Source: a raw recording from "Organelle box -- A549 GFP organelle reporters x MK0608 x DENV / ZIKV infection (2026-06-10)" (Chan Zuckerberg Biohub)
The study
Live A549 human lung adenocarcinoma cells carry one GFP organelle marker and one mCherry virus reporter. Wells combine MK-0608, an inhibitor of viral genome replication, or DMSO vehicle with no infection or with dengue or Zika virus. The collection allows organelles and reporter to be compared across these conditions.

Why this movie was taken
It is one of 16 fields of well D4 (Zika virus plus MK-0608, 30 µM); fields may overlap and are not independent replicates. Comparison wells are Zika with DMSO, and uninfected with DMSO or MK-0608. Top left: GFP-SEC61B (endoplasmic reticulum), maximum projection that may not span the whole cell depth. Top right: label-free phase, one plane. Bottom left: mCherry pAL17, a Zika translocation sensor; from general knowledge, such sensors are anchored in the ER and move to the nucleus once cut by viral protease. Bottom right: merge, GFP green, mCherry magenta. Spinning-disk confocal, 0.352 µm per pixel, gamma 0.7, fixed contrast; bright parts can saturate. Only four frames, 0, 6, 12 and 18 h after the first; filming began a few hours after virus addition, dose not given. No correction for bleaching, drift or focus.

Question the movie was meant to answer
In Zika-exposed cells given MK-0608, do sensor distribution, ER marker or cell appearance change over 18 h, and how does this compare with the other conditions?

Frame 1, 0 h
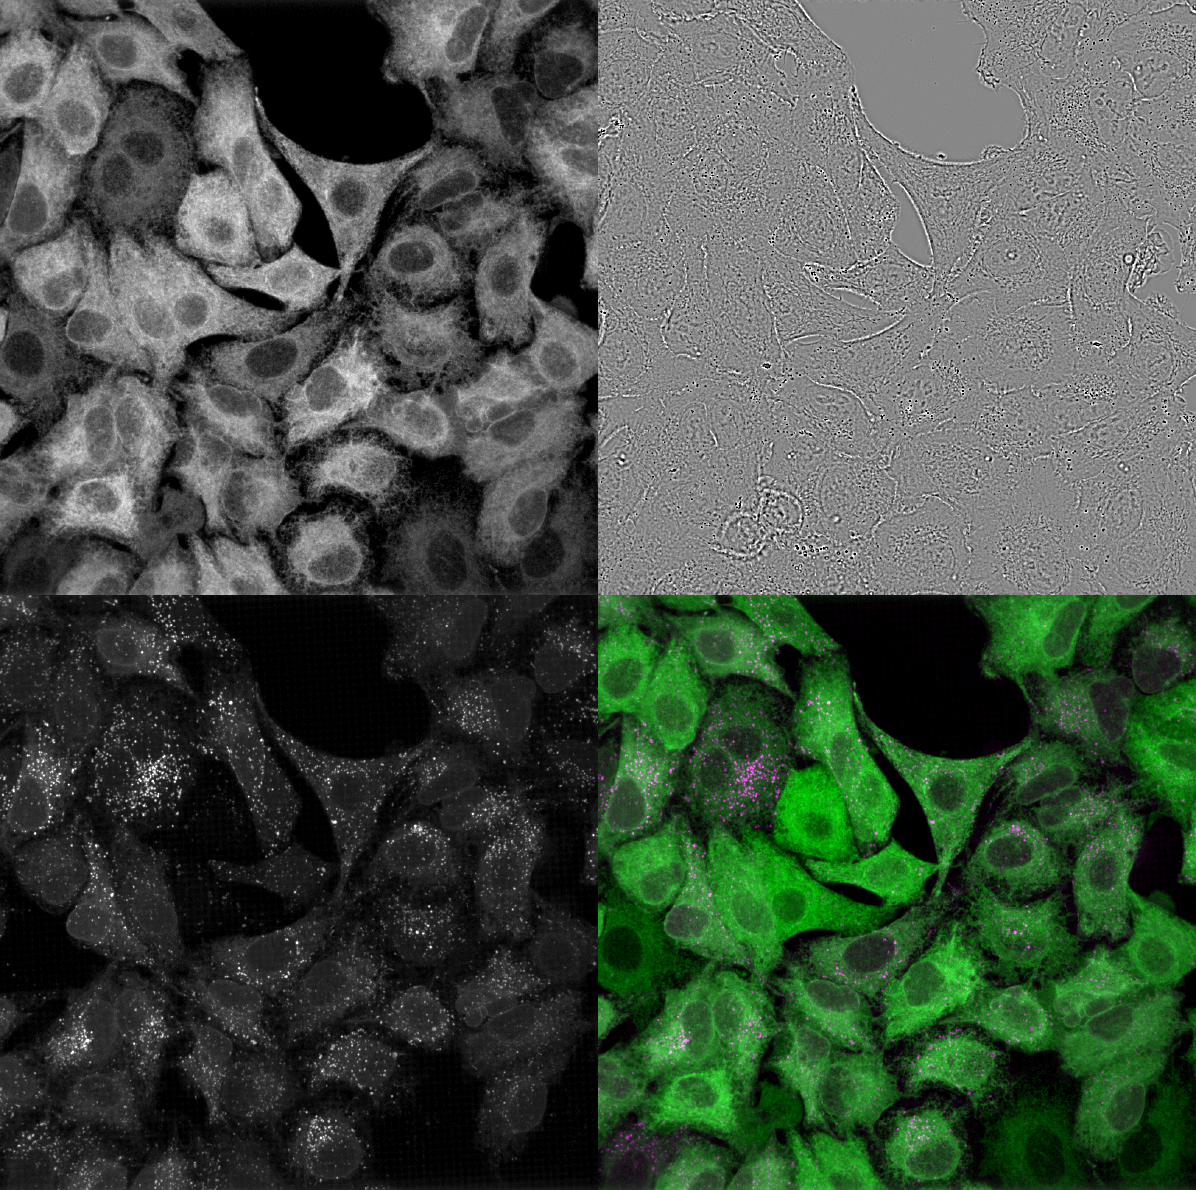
These A549 lung carcinoma cells form an almost confluent epithelial sheet, and their endoplasmic reticulum is both the Sec61 protein-entry site and the place where Zika would build its replication compartments. Incoming Zika RNA is translated there into a polyprotein, which the viral NS2B-NS3 protease helps cut. The sensor is probably tethered to the same membrane, so protease activity should free mCherry to enter the nucleus. MK-0608, known from other work as a nucleoside analogue that stops viral RNA synthesis, does not directly block entry or first translation. The experiment therefore asks whether protease ever accumulates enough to move the sensor.

So far the cells show no clear sign of sensor release: nuclei are no brighter than the surrounding cytoplasm, where mCherry forms a faint haze, with a rim around some nuclei, plus many puncta. The puncta often cluster beside the nucleus and lack matching SEC61B spots, so they may be mCherry accumulating in lysosomes rather than a viral structure. SEC61B outlines nuclear envelopes and a fine peripheral network, without an obvious large perinuclear ER mass. Its level varies between cells, probably through unequal expression. Most cells are spread and attached, bordering open gaps. This early state cannot separate drug protection from cells that are uninfected or not yet far into infection.

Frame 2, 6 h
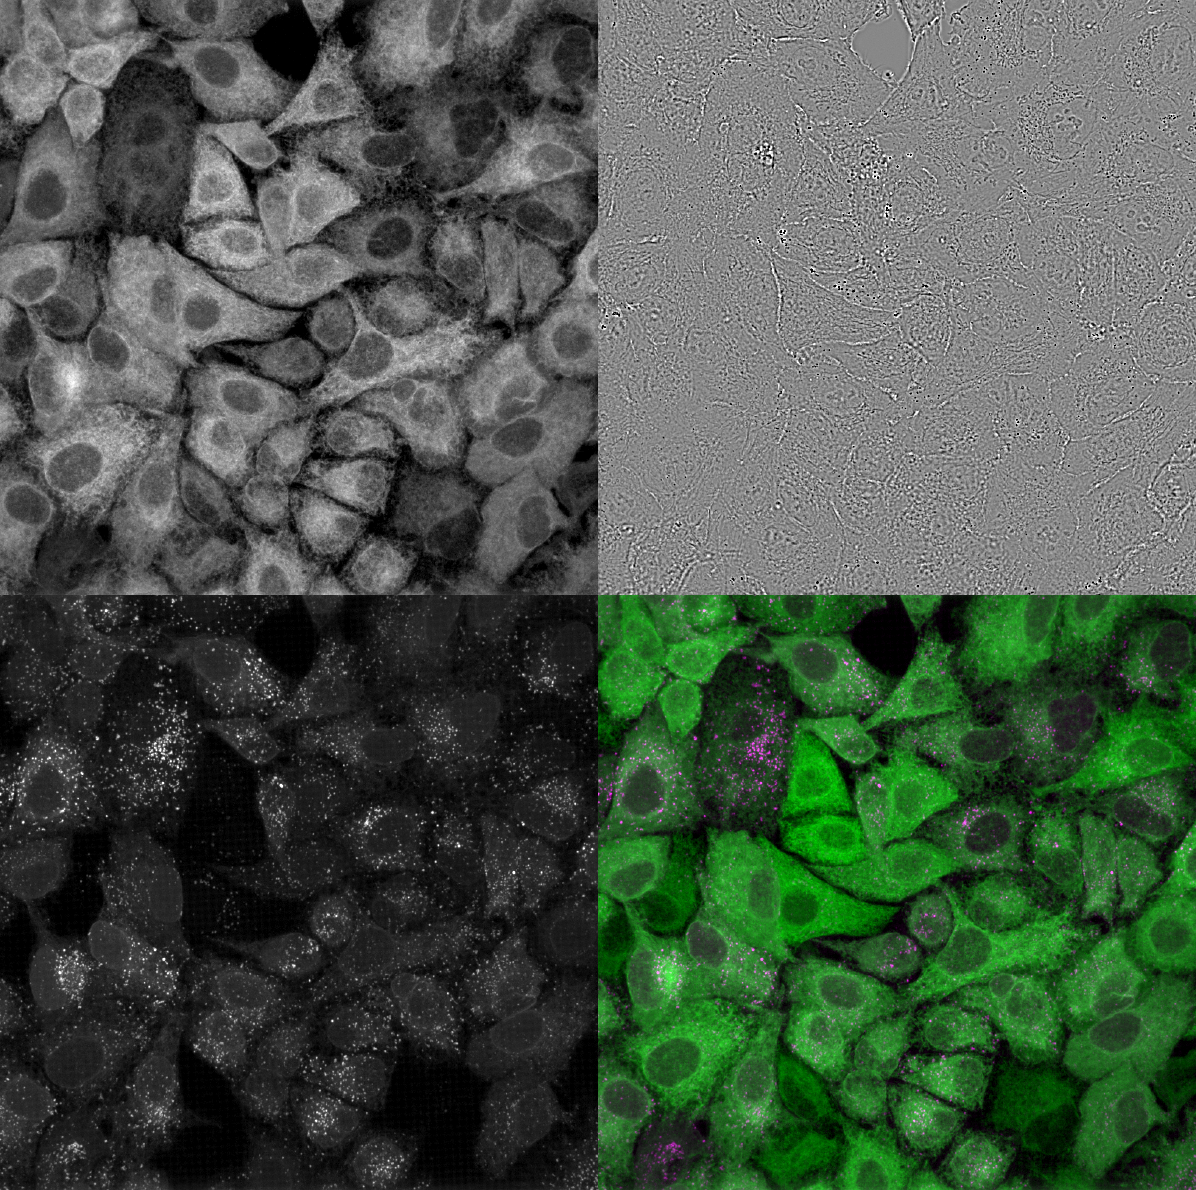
The epithelial sheet keeps growing and closing its gaps, so the Zika-exposed cells stay motile and probably proliferative under MK-0608. Cells have moved into most of the large opening: cell-free area falls from about 9% to 1% of the field. The strongly SEC61B-positive, sensor-poor cell beside the large, heavily punctate cell now appears as two smaller neighbours with the same labelling, probably daughters that inherited its expression levels. Other small paired cells also suggest division, though the 6 h interval hides mitosis itself.

Most cells still show no clear sensor release: nuclear mCherry only about equals the cytoplasmic haze, and puncta persist beside nuclei. Two cells hint at an earlier start. In one near the field's edge, the nucleus is roughly twice as bright as the cytoplasm away from its puncta, and SEC61B forms a bright juxtanuclear patch; a large SEC61B-poor cell beside the former opening has a nucleus slightly brighter than its outer cytoplasm. These are probably the first traces of protease activity and ER remodelling, but both signals are weak and a thicker region could contribute.

Low protease activity elsewhere fits slowed replication, but also uninfected cells or too little time. Sensor-poor cells can barely report cleavage, so their dark nuclei are weak evidence. Elsewhere SEC61B remains mostly a network with nuclear rims.

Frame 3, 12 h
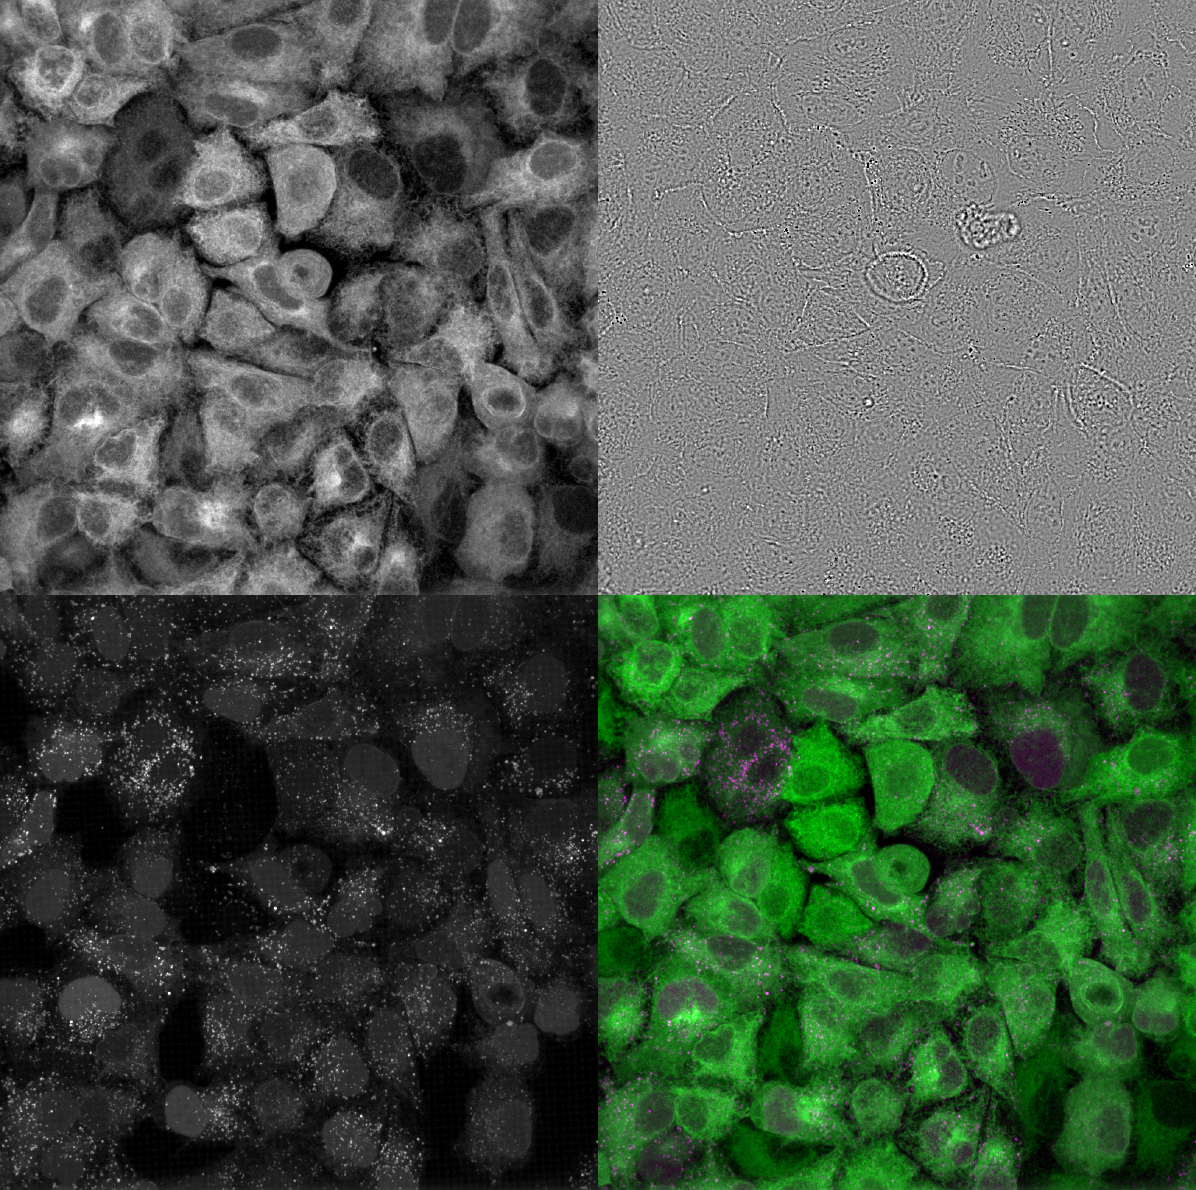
Some cells have now cut the sensor, so Zika protease has probably built up in them despite MK-0608. In about a quarter of sampled sensor-expressing cells, nuclear mCherry stands at least half again above the nearby cytoplasm. It is strongest in a cell that seems to be the one with the 6 h ER patch and in another low in the field; both pair it with a bright SEC61B mass beside the nucleus. That probably reflects ER gathering under viral nonstructural proteins, as described in Zika-infected cells (PMC10754076). The large SEC61B-poor cell shows a fainter nuclear signal without a clear mass.

The response is uneven: the heavily punctate cell has plenty of sensor but still-dark nuclei, so puncta alone do not report cleavage. Infection may escape the drug in some cells, or protease from incoming RNA may suffice. Unspecific leakage or drug toxicity is unlikely, because nuclei do not fill in uninfected fields at the same time, with or without MK-0608. In a Zika-DMSO field most sampled nuclei are already filled (19 of 23), so the drug probably slows the infection.

The sheet has closed its upper gap and still divides: two cells look mitotic, with SEC61B and sensor excluded from a compact centre, one of them fully rounded. A shrunken, blebbed body lies nearby without an evident SEC61B-labelled cell beneath its outline. It suggests a death, but similar bodies lay on the sheet at 0 h, so its timing is unknown.

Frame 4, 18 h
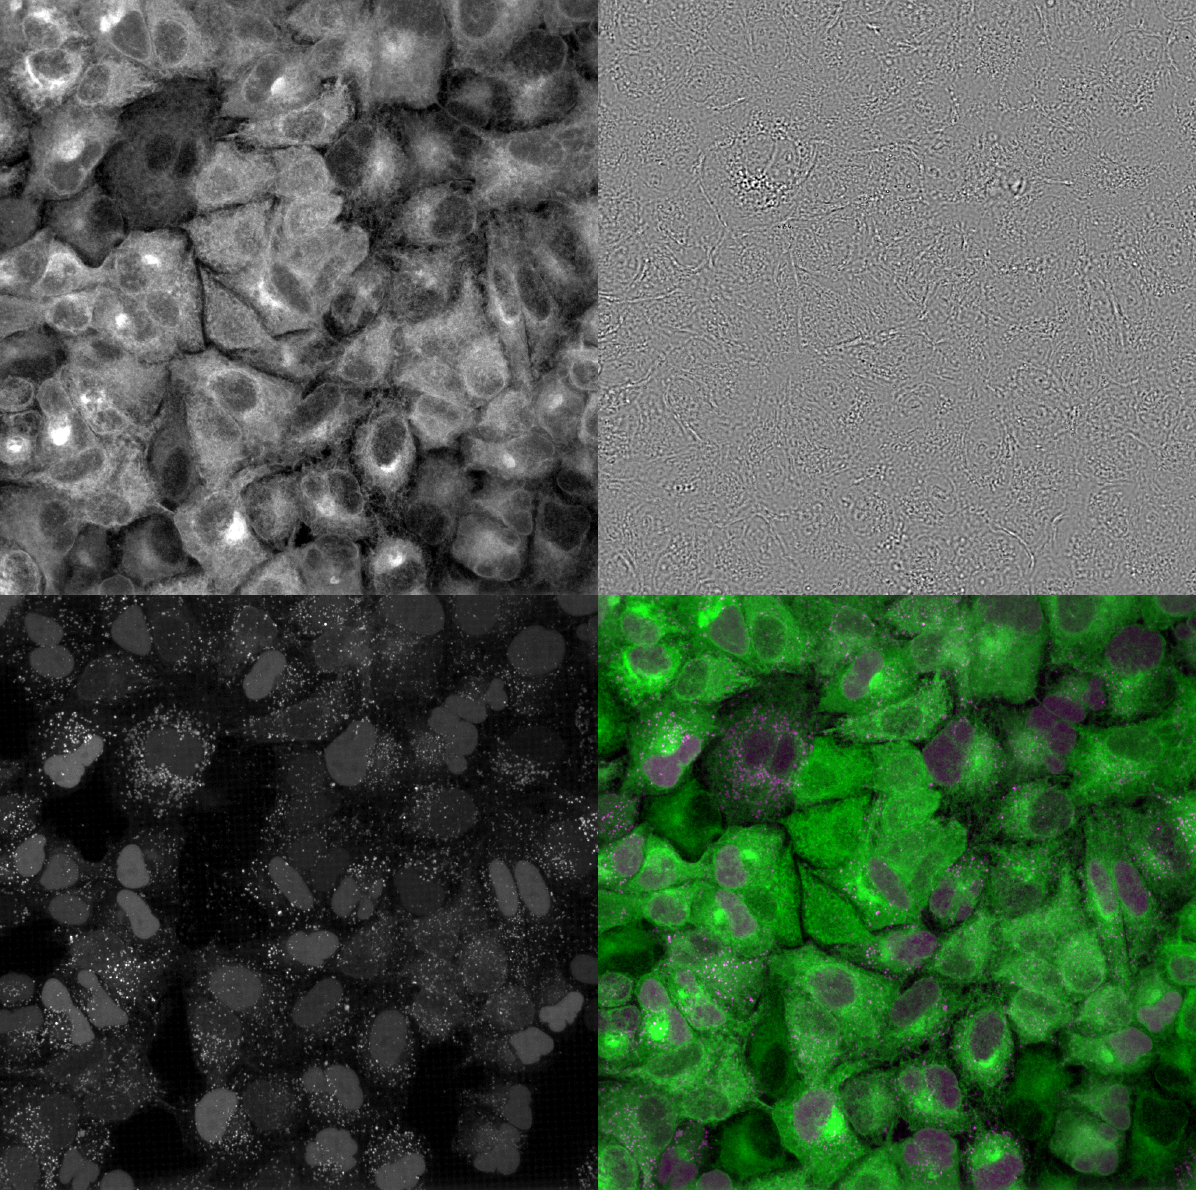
Sensor cleavage has spread to most sensor-expressing cells, so Zika protease is probably accumulating across much of the sheet despite MK-0608. Nuclear mCherry clearly exceeds the cytoplasm in about three quarters of sampled cells, against a quarter at 12 h, and even the heavily punctate cell's nuclei have begun to fill. The ER changes in parallel: SEC61B gathers into dense juxtanuclear masses in many of these cells, and several nuclei are indented or kidney-shaped beside them. In Zika-infected glial cells, the ER similarly collects into one compartment beside a bean-shaped nucleus (PMC8699624). Lobed nuclei also occur in uninfected cells here, so shape alone is not a sign of infection.

Replication is therefore probably slowed rather than stopped, although viral protein made without full RNA amplification could contribute, since ER clusters can form without active viral polymerase (PMC10754076). A Zika-DMSO field had most nuclei filled by 12 h and now carries brighter nuclei, many of them deeply lobed, so the drug appears to delay the response by roughly 6 h. Late-responding cells could be slow primary infections or secondary spread; 6 h sampling cannot tell.

Several sensor-poor cells lack an ER mass, so they may be uninfected. Sensor expression alone is unlikely to explain the masses: uninfected cells with the same sensor fill no nuclei and show no comparable rise in dense ER. The sheet stays confluent, judged mainly from SEC61B because phase has lost focus, without widespread death.

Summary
The ER serves these A549 cells as both secretory membrane and the place where Zika makes its proteins and copies its RNA. Viral protease made there should cut the mCherry sensor and free it to enter the nucleus. MK-0608 should act after first translation, by limiting RNA synthesis; in other work the same nucleoside acts when Zika RNA synthesis begins (PMC4862633). At 0 h, mCherry was cytoplasmic haze and puncta, and SEC61B a network with nuclear rims. By 6 h, cells had closed most of the open gap and probably divided; two cells hinted at nuclear sensor, one with a juxtanuclear SEC61B patch. By 12 h, mCherry filled about a quarter of sampled nuclei, a few beside dense SEC61B masses. By 18 h, about three quarters were filled, and many cells had ER masses and indented nuclei. Viral protein production, and probably replication, advanced despite the drug, although primary infection and later spread cannot be separated. The sheet stayed confluent; a blebbed body at 12 h suggests a death, but similar bodies were present at 0 h.

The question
Yes, all three features changed. The median nucleus-to-cytoplasm sensor ratio rose from about 0.8 at 0 h to 1.0, 1.1 and 2.8 at 6, 12 and 18 h. SEC61B gathered into juxtanuclear masses, hinted at in one cell at 6 h and common by 18 h. Cell appearance changed through gap closure, crowding and nuclear indentation, without widespread death.

The comparison fields point the same way. Uninfected cells with DMSO or MK-0608 crowded and closed gaps but filled no nuclei and developed no comparable ER masses over 18 h, so crowding, imaging, drug or sensor alone are unlikely causes. Zika-DMSO fields began releasing sensor by 6 h, had most nuclei filled by 12 h (19 of 23 sampled in one field), and ended with brighter, often deeply lobed nuclei. A second MK-0608 field matched this movie. MK-0608 therefore appears to delay the response by roughly 6 h without preventing it. Each condition was checked in only one or two fields of a single well, at 6 h spacing, so the size of the delay is approximate.

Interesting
1. ER crowding and sensor release may be only loosely coupled. One cell showed an SEC61B patch and a brighter nucleus together at 6 h, whereas the SEC61B-poor cell had nuclear mCherry at 12 h without a clear mass. Dim SEC61B may hide one. Known work forms ER clusters with viral nonstructural proteins alone (PMC10754076), so remodelling need not wait for RNA copying. Confidence is low; imaging every 15–30 minutes with NS3 and double-stranded RNA staining would test it.

2. Nuclei are often kidney-shaped or lobed at 18 h, and more deeply lobed in Zika-DMSO fields. Some uninfected nuclei are lobed too, so infection probably exaggerates an existing tendency. Pressure from the ER mass is possible; cytoskeletal pulling is another explanation. Volume imaging with lamin and microtubule labels, plus microtubule disruption, could separate these, with the caution that microtubule loss also disorganises the Zika compartment (PMC8699624).

3. Adjacent cells sometimes respond alike, such as two slender neighbours whose nuclei brightened together between 12 and 18 h. A similar narrow pair stood there at 6 h where one broader cell had been, so they may be sisters, or neighbours infected together. Confidence is low. Lineage tracking would test inheritance; virus-neutralising antibody added after entry would test extracellular spread.

